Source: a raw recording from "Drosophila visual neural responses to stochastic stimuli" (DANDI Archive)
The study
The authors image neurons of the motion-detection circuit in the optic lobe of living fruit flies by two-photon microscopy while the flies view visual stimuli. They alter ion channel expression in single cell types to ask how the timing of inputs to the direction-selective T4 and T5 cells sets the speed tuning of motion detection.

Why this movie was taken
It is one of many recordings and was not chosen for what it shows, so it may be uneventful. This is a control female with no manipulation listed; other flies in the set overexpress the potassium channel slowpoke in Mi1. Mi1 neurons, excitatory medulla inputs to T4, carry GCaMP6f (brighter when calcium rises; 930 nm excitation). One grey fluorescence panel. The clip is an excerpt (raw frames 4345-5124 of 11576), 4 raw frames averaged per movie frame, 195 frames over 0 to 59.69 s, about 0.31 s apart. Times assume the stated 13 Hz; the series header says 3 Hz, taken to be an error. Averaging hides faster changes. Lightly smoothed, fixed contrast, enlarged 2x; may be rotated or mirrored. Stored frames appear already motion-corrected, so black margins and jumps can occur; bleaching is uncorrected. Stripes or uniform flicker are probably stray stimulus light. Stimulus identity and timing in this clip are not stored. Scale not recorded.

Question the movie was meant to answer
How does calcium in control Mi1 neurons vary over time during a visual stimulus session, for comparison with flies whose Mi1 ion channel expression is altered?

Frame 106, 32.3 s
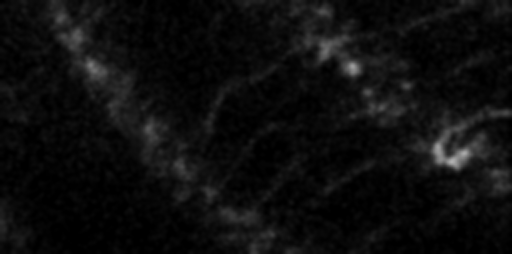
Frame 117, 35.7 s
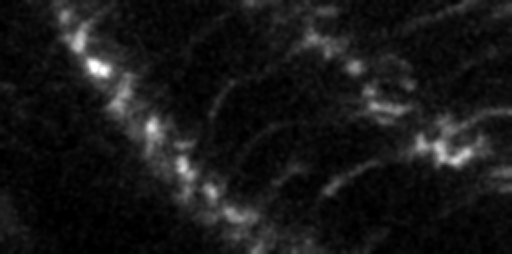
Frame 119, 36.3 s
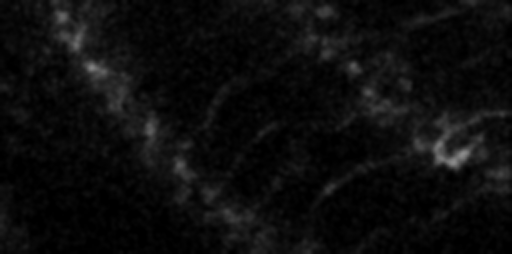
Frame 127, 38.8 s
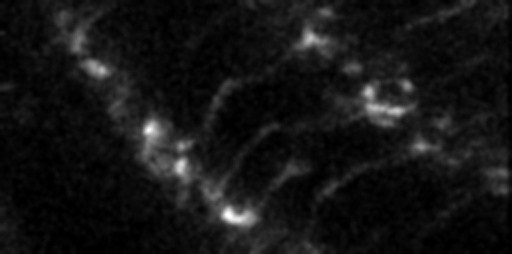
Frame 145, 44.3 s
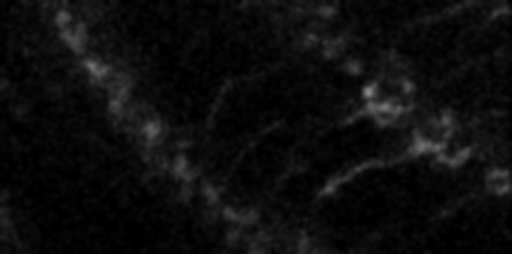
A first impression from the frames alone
The compact arbor follows the non-adjacent edge cup more than the large cup beside it. Seen: at 32.3, 33.8 and 52.6 s the compact arbor and edge cup are both relatively bright while the large cup between them is weak. At 40.9 and 42.5 s the large cup is at its brightest and both the others are nearly silent. At 59.7 s the large cup is bright again, with the compact arbor weak and the edge cup silent. Correlation along this row therefore seems not to fall off simply with distance. Established: Mi1 is retinotopic with about one cell per column, so a smooth local stimulus should couple nearest neighbours best. Inference: the section may cut obliquely through a two-dimensional column lattice, so cells adjacent in the image are not adjacent in visual space, or the stimulus may have structure at about two-column spacing. The notes grouped the compact arbor with its neighbours and did not describe this. 19.1 and 22.8 s fit less well.

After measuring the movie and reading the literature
One episode made a fly-cell pairing look selective
Late in this one-minute recording a fly visual cell brightened with a cell two places along the row more than with the cell between them, but almost all of that contrast comes from a single episode in which the in-between cell lit up without either of them.

Mi1 neurons are the ON-pathway columnar cells that excite T4, about one per medulla column. The reader saw a compact arbor that seemed to follow an edge cup two places along the presumed M5 row rather than the large cup beside it.

What cannot be tested comes first. The stimulus is not stored, so receptive fields and a stimulus cause are out of reach; there is no z-stack, and no other movie shows this pair.

The frames were read correctly, apart from the compact arbor at 59.7 s, which is mid-range rather than weak. In frames 106-195 the compact arbor correlates 0.83 with the edge cup and 0.11 with the large cup. Shifts and saturation are small, and light spreading from the edge cup is unlikely because the large cup between them hardly shares its signal (0.08).

The selectivity claim rests on one episode. Between frames 122 and 146 the large cup is bright while the compact arbor and edge cup are low. Without those frames, the late window gives 0.81 for edge cup and 0.74 for large cup, and the rest of the clip favours the large cup, 0.70 to 0.64. In frames 1-105 the large cup is already the better match, 0.77 to 0.54. Over the whole clip the upper arbor is the best partner (0.77 against 0.67), which meets the reader's own refutation condition.

A weaker claim remains open: that the compact arbor and edge cup share slow activity. They are positively correlated in four of four sections, and all three edge-cup episodes overlap a compact one. But all four compact episodes overlap the upper arbor, and three overlap the large cup, one barely. Against surrogates that keep the fast common signal, the pair has p=0.03 alone and about 0.1 once the choice of pair is allowed for. Shared receptive-field coordinates or an oblique cut through the two-dimensional Mi1 grid could explain it; so could chance.

In the five other movies, 3 of 416 widely spaced trios, in two movies, had a middle cell that was the odd one out in both halves; the main clip had 0 of 12. Pair correlations there repeat between halves (0.42-0.85), which counts against unstable pairing as a general property. Correlation falls with image distance in four of six movies.

The source paper could not be opened. The nearest paper read, PMC6823504, images Mi1 arbors under full-field noise and reports temporal filters. What is left as new is one pair in one clip, not shown to exceed chance.

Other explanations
1. Real shared drive: oblique section through a two-dimensional column grid, or a bar stimulus giving two cells a common coordinate (about 25%). For: compact/edge cup positive in 4 of 4 sections; Mi1 rows are not generally straight; cup and edge cup share little (0.08); 3 trios elsewhere persist in both halves. Against: order reverses in frames 1-105 and depends on one episode, although a non-stationary or sparse stimulus could also do this; correlation falls with image distance in 4 of 6 movies. Needed and not possible: stimulus record, receptive fields.
2. Compact ROI mixes two cells, for example an out-of-plane neurite (about 7%). For: upper plus edge cup explain 83% of it. Against: no scatter seen beside the cup. Its r=0.97 partner shows the same mixture, which fits one cell but does not exclude mixing. Needed and not possible: a z-stack.
3. Motion, focus, saturation or stray light (about 3%). Against: shift and saturation small. For: background correlates with arbors (0.20-0.79), probably arbor light; one background cannot explain the selective pairing.
Full-field noise, used by the same laboratory on Mi1, could explain the common fast part only; whether it was shown here is unknown.

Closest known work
Nearest opened: PMC6823504 (passages read). Same: Mi1, two-photon at about 13 Hz, separate arbor ROIs, D. A. Clark's laboratory. Different: voltage and glutamate indicators, full-field binary noise, temporal filters; no pairwise correlations in the passages read. Left as new: only one candidate pair with shared slow episodes in one clip, not established as more than chance.
PMC12488493 (passages read): 779 Mi1 cells mapped to a two-dimensional grid, rows not generally straight; anatomy, not activity.
PMC13211874 (passages read): GCaMP6f in Mi1 with 5 by 60 degree noise bars, which could couple cells sharing a coordinate (inference); no skip-neighbour analysis in the passages read.
PMC5435463 (title and abstract only): T4 input connectome.
Searches 29, 30 and 33 returned nothing matching.

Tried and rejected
Drift, identical frames, saturation and scatter: do not explain it. Lag: best compact/edge-cup lag 0.6 s, r 0.75. Common-signal regression leaves the preference (0.60 against 0.19), so the common signal is not the cause. Dropping other episodes one at a time leaves edge at or above cup over the whole clip (0.57-0.77 against 0.37-0.53); only dropping frames 122-146 reverses it. Distance decay in the main clip r=-0.07 with 6 cells, uninformative; others -0.04, -0.24, -0.41, -0.70, -0.56. My first argument, that low half-to-half reproducibility (0.09) proves chance pairing, is withdrawn. 'Artefact' means window selection, not an optical fault.
PROCESSING: 4-frame averaging cannot create multi-second, arbor-specific episodes but hides fast ones; the fixed gamma was undone before measuring, with mild clipping. The single optical plane makes image neighbours uncertain neighbours in tissue. Excerpting (780 of 11576 raw frames) and the late window could produce the apparent selectivity.

